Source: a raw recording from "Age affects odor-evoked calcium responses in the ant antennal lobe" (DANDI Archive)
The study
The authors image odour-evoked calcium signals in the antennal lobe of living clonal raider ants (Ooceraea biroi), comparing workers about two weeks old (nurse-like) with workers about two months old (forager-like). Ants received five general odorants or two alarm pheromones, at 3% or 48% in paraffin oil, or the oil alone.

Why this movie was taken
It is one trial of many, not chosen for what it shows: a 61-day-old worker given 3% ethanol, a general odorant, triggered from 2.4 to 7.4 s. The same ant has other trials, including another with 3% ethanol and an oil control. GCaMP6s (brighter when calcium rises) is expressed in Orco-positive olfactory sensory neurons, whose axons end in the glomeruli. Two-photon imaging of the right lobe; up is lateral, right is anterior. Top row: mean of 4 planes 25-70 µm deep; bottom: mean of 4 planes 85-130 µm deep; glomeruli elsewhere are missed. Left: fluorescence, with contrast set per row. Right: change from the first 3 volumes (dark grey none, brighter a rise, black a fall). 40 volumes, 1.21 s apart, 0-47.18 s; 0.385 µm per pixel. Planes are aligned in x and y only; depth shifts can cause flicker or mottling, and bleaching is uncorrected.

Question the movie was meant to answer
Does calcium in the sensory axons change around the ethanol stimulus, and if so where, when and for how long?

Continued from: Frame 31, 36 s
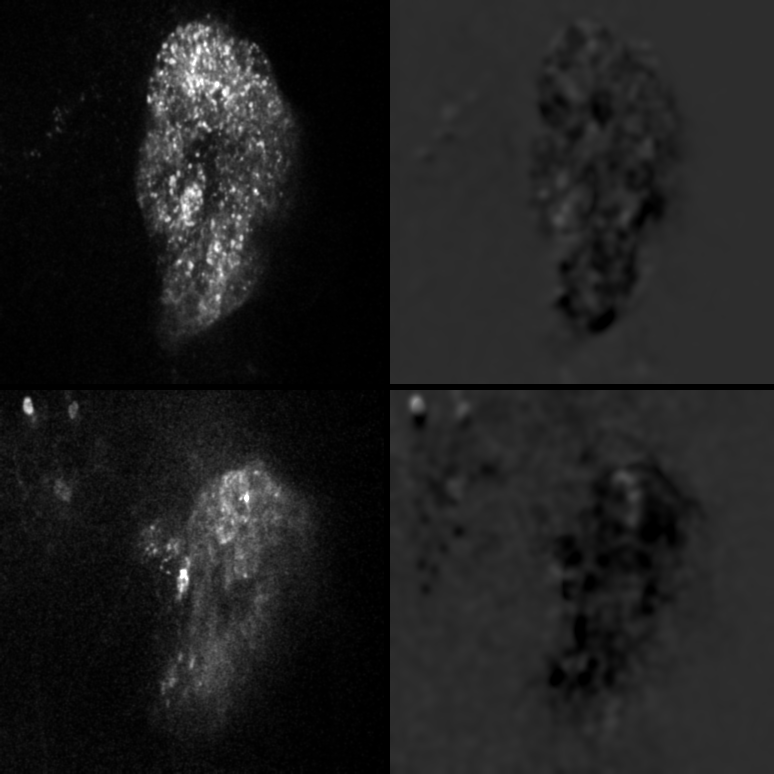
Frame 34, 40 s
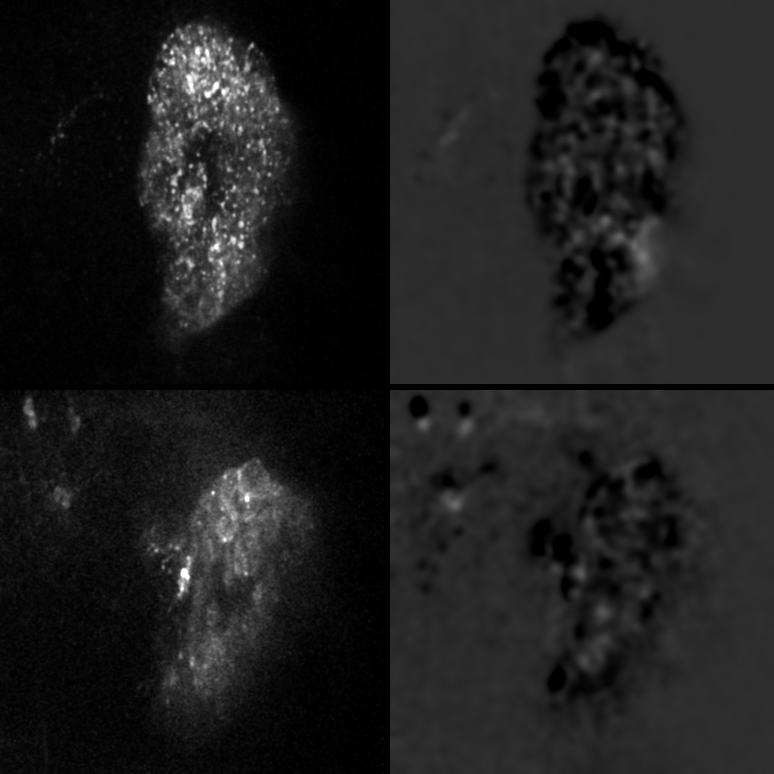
The lobe holds its displaced position until 38 s, then swings back and lurches again by 40 s, 33 s after ethanol offset; its sensory axons still show no identifiable odour response. The bright bodies outside the lobe keep their lateral rise and medial fall at 38 s, begin reversing at 39 s, and by 40 s are dim, drawn out and offset medially.

At 40 s the superficial lobe loses labelled neuropil around its lateral end and much of its anterior margin, while a smooth rise fills the notch on that margin near the medial lobe. This rise appears within one volume along a moving border, so neuropil entering the planes explains it better than an activated glomerulus.

The punctate cluster behind the deeper lobe dims, partly repeating the 28 s lurch. Patchy rises appear in the deeper lobe just lateral to its medial end, while the falls at that end persist. The deeper lobe as a whole stays about 13% below its start even as the bodies swing, so this loss no longer follows their position; bleaching or a lasting change in depth may contribute. Muscle contraction remains the probable, unseen cause of the lurch.

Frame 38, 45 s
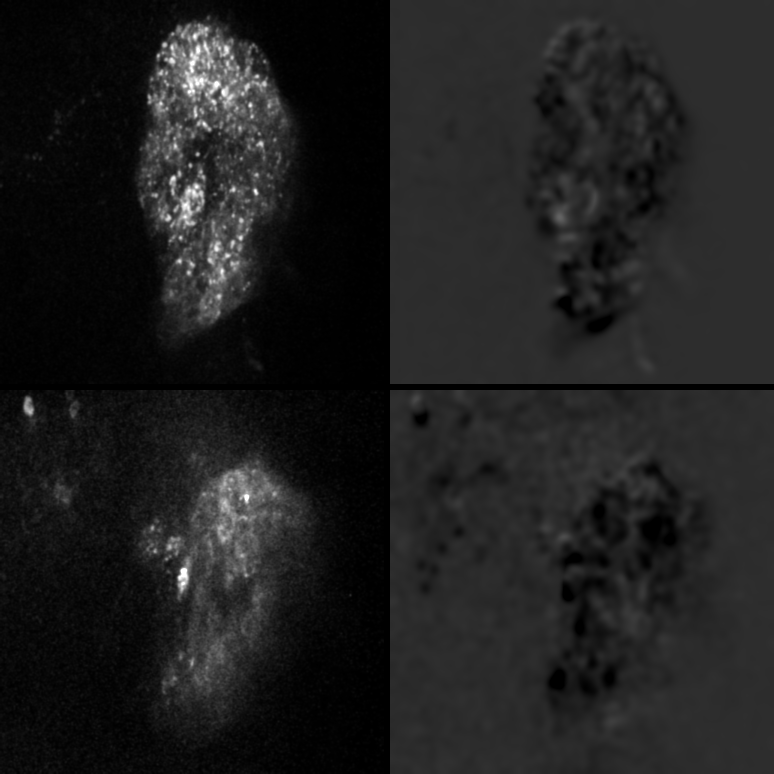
The lobe recovers from its second lurch over several volumes rather than springing back in one, and its sensory axons show no identifiable ethanol response almost 38 s after offset. The bright bodies outside the lobe go from medially offset at 40 s to falls alone at 42 s, then to lateral rises with medial falls at 44 s, weaker by 45 s. They have swung past their starting position. Deeper falls deepen at the medial end and anterolaterally at 44 s, but the deeper lobe as a whole hardly changes.

Superficially, the lateral end regains its neuropil first, while the medial tip stays depleted until it partly recovers at 45 s, so the lobe probably untilts unevenly. The rise in the anterior notch vanishes at 41 s, returns at 42–44 s and is gone at 45 s, further evidence for moving neuropil.

The bright posterior cluster again gains a ring-like rise by 45 s, without odour, so its ring at 7 s was probably a change in depth too. The patch beside it that brightened during the odour stays within about 4% of its start at 44–45 s, so the ring's return does not reproduce that earlier rise.

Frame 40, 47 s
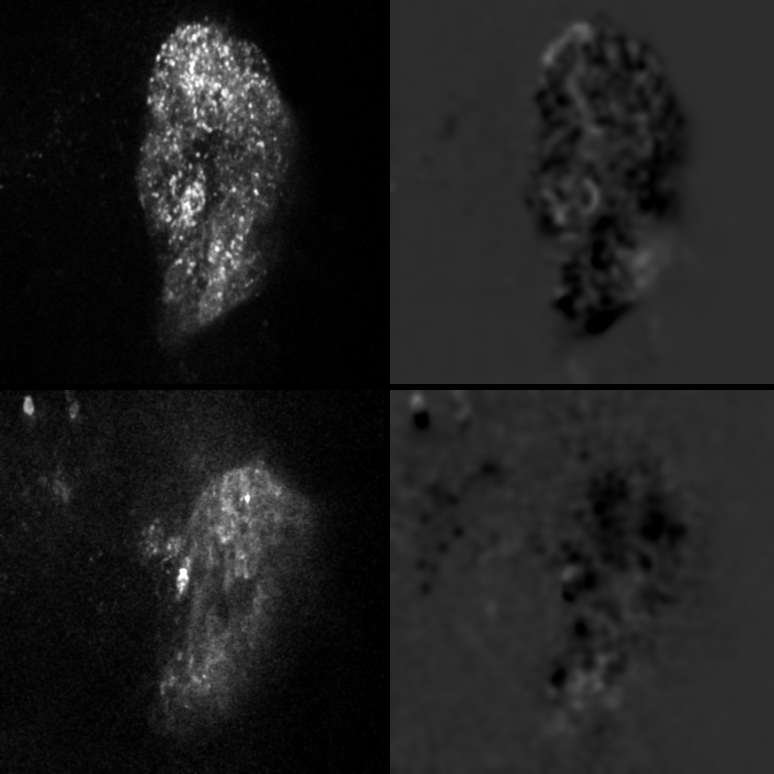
The lobe ends the recording still displaced, and its sensory axons show no identifiable ethanol response almost 40 s after offset. The superficial medial tip and anterior margin lose signal again from 46 s, and by 47 s a patchy rise replaces some of the deeper medial falls, repeating the opposition between depths that suggests sinking. A thin rim of rise on the posterolateral border, opposite the anterior falls, adds a probable posterior shift or tilt. The rise in the anterior notch also returns, without odour.

The bright bodies keep their lateral rises and medial falls, while the structure on the deeper posterior edge gains a rise beside its fall at 47 s, as displacement would produce. Lasting falls in the central and anterolateral deeper lobe could include some bleaching.

The ring around the posterior cluster is present again, yet the patch beside it is slightly below its start, so this position of the lobe does not reproduce that patch's rise during the odour. The rise remains the best candidate for a response, but a repeat without such movement is needed to confirm it. Other weak activation could be hidden by movement or lie in unsampled glomeruli.

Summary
Orco-positive sensory neurons carry odour signals from the antenna to antennal-lobe glomeruli, where GCaMP6s reports calcium in their axons. At 0 s the resting axons glowed as dense, punctate neuropil, with little change from baseline. The superficial medial margin was already moving by 1.2–2.4 s, before odour could explain it. During the ethanol pulse (2.4–7.4 s) this deformation grew, while a patch about 12 µm across in the posterior superficial lobe brightened by about a quarter. From about 7 to 18 s the superficial lobe mostly held one displaced position; the lobe then rocked and tilted until 27 s, superficial losses often accompanying deeper medial gains. A large lurch at 28 s largely reversed by 29 s, and a second at 40 s recovered over several volumes. The deeper lobe stepped down at 36 s and stayed dim. The lobe was still displaced at 47 s. Muscle contraction or haemolymph pumping probably drove the movement, but neither was visible. Moving structures explain most apparent calcium changes; bleaching may contribute to the lasting deeper falls.

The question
This movie answers the question only partly. The best candidate is the posterior superficial patch: 24% above baseline at 5 s, 11–16% from 6 to 11 s, and near baseline by 12–13 s. It does not simply follow the ring pattern in the neighbouring cluster, which strengthened as the patch faded and recurred at 45–47 s without it. If real, this is a brief response at one glomerulus-sized site. It is not proven: movement elsewhere in this lobe produced rises as large without odour. In the same ant's repeat ethanol trial this site did not rise clearly above its pre-odour level, although that brain drifted in depth. The oil trial showed no rise there but brief rises of similar size and timing elsewhere. The deeper medial rise was strongest at 13 s, after offset, and returned later, so movement explains it better. Weak responses or inhibition could be masked or lie in unsampled glomeruli.

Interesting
1. The brain moves in bursts, with lurches at 28 and 40 s amid smaller rocking. Movement is nearly certain; its cause is a guess, perhaps antennal or feeding muscles or haemolymph pumping. Faster imaging with a calcium-insensitive fluorophore, alongside muscle recordings or video of the mouthparts and antennae, would test this.

2. The bright posterior superficial glomerulus, or cluster, looks ring-like from 7 to 18 s and at 45–47 s, and a loop is visible at the medial tip from 2.4 s. Sensory terminals may concentrate in a glomerular shell around a core of other neurites, as in honeybees, where labelled receptor axons branch mainly in the outer regions of glomeruli (PMC4148592). Confidence is moderate, because the imaging depth varies. High-resolution stacks with synaptic and projection-neuron labels would test it.

3. Bright bodies lie outside the deeper lobe, and a third, dimmer one appears joined to a thin process at 28 s. A similar process is in view throughout the opening of this ant's oil trial, so it is a lasting structure. They could be central neurons expressing the transgene, or autofluorescent tissue such as trachea. Confidence in their identity is low. Co-staining for GFP, Orco and nuclei, with transgene-free controls, would distinguish these.

